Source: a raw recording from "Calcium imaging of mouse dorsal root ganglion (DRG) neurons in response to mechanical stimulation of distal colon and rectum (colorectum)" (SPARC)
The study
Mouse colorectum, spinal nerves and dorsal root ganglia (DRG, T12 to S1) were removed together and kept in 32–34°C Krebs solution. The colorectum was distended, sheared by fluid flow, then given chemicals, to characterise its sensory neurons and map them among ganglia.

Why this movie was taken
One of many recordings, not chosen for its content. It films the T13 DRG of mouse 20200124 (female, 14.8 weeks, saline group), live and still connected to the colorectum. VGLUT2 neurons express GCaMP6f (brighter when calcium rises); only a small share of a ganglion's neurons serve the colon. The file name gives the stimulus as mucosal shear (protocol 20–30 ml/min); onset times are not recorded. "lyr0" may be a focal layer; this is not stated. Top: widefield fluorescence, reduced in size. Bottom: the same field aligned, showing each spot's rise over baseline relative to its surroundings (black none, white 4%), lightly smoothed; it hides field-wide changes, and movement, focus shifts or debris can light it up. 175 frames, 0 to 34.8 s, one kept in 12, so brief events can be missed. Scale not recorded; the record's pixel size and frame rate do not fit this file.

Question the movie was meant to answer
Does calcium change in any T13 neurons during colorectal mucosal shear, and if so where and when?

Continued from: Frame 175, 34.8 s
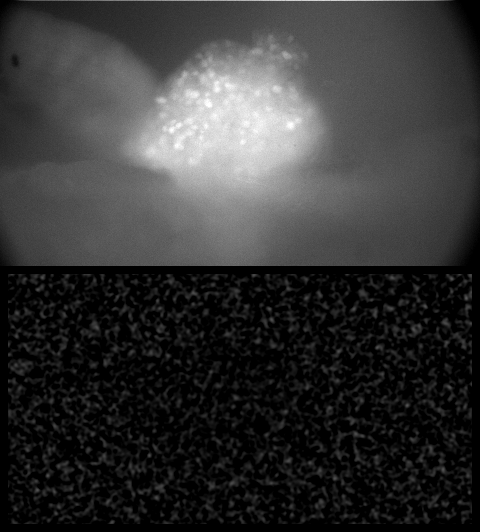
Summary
The T13 ganglion carries sensory signals in neurons whose spikes, generated at sensory endings, along axons or in the soma itself, should admit calcium through voltage-gated channels and brighten GCaMP6f before pumps and buffers clear it. Most labelled somata stayed quiet throughout. A flank neuron, already active at 0.0 s, fired irregular bursts peaking near 0.6, 3.0, 4.4, 6.6 and 7.6 s. After a lull with one small event at 11.0–11.2 s it fired near 14 s, then held its signal at the display ceiling from about 17.0 to 18.6 s. Its half-times were about 0.4–0.7 s, and it afterwards gave only weak events near 23, 27.5, 29 and 33 s.

A second neuron, three to four soma widths away, crept up from about 4.5 s to a peak near 8.3 s. It fired near 16.7 s, was active longest at 22.0–28 s, and stayed weakly active until about 32–33 s. A third, in the upper middle, was active near 8.6–11 s and 27.2–29 s. A fourth, about four soma widths beyond it toward the large adjoining tissue, was active mainly at 17–25 s, and weakly near 26.4, 28 and 34 s. By 34.8 s no clear activity remained.

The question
Partly answered. Calcium changed in about four T13 neurons: convincingly in the flank neuron, well supported in the second and fourth, and probably in the third. Compact spots in fixed places, with separate timing and repeated decay, favour neuronal activity over movement; the ganglion itself barely moved. A faint upper-edge spot only faded slowly, and did so in a distension recording with the same layer label too, so it is probably not a shear response.

The movie does not show that shear caused any of this. Flow onset is unknown, one cell was active at the first frame, and nothing identifies these cells as colonic. Other recordings of this ganglion weaken a simple shear reading for the flank cell. The same place was active during distension and in two other shear runs, in one of which it stayed quiet for the first 14 s. Spontaneous firing or sensitivity to several stimuli could explain that. The second and fourth places showed no clear activity in those three recordings. Sparse sampling and subtraction of field-wide changes could still hide brief or widespread responses, and durations rest on a frame rate the record does not confirm.

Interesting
The flank neuron switched from brief bursts to a discharge of about two seconds, then nearly stopped. This could reflect changing mechanical drive, adaptation, or intrinsic or injury-induced bursting. The pattern is clear, its cause unknown. Recording with flow off, with timed flow steps, and with the nerve blocked between colon and ganglion would separate these; a similar lidocaine block on the nerve has exposed firing that arises in the periphery (PMC11017743).

The second neuron first brightened as a slow ramp over about 3.5 s rather than a sharp burst, and did not fully regain its opening level. Its later 5 s plateau ended with a half-time of under a second, so repeated spiking probably sustained it, suggesting a different firing style from the flank cell. I am moderately confident; a slow focus change could contribute to the ramp. Known spike trains delivered to the nerve, with simultaneous soma recording, would calibrate both cells.

The flank and second neurons lie close together yet often fired at different times. That argues against strong coupling through neighbouring cells or glia. In another mouse study none of 148 dye-filled DRG neurons was coupled at 3 months, though coupling appeared with age (PMC9916822). Confidence is moderate, since some events overlapped, including flank–fourth near 23.0 s and flank–third near 27.4 s. Cross-correlation at full frame rate, with and without gap-junction blockers, would test it.

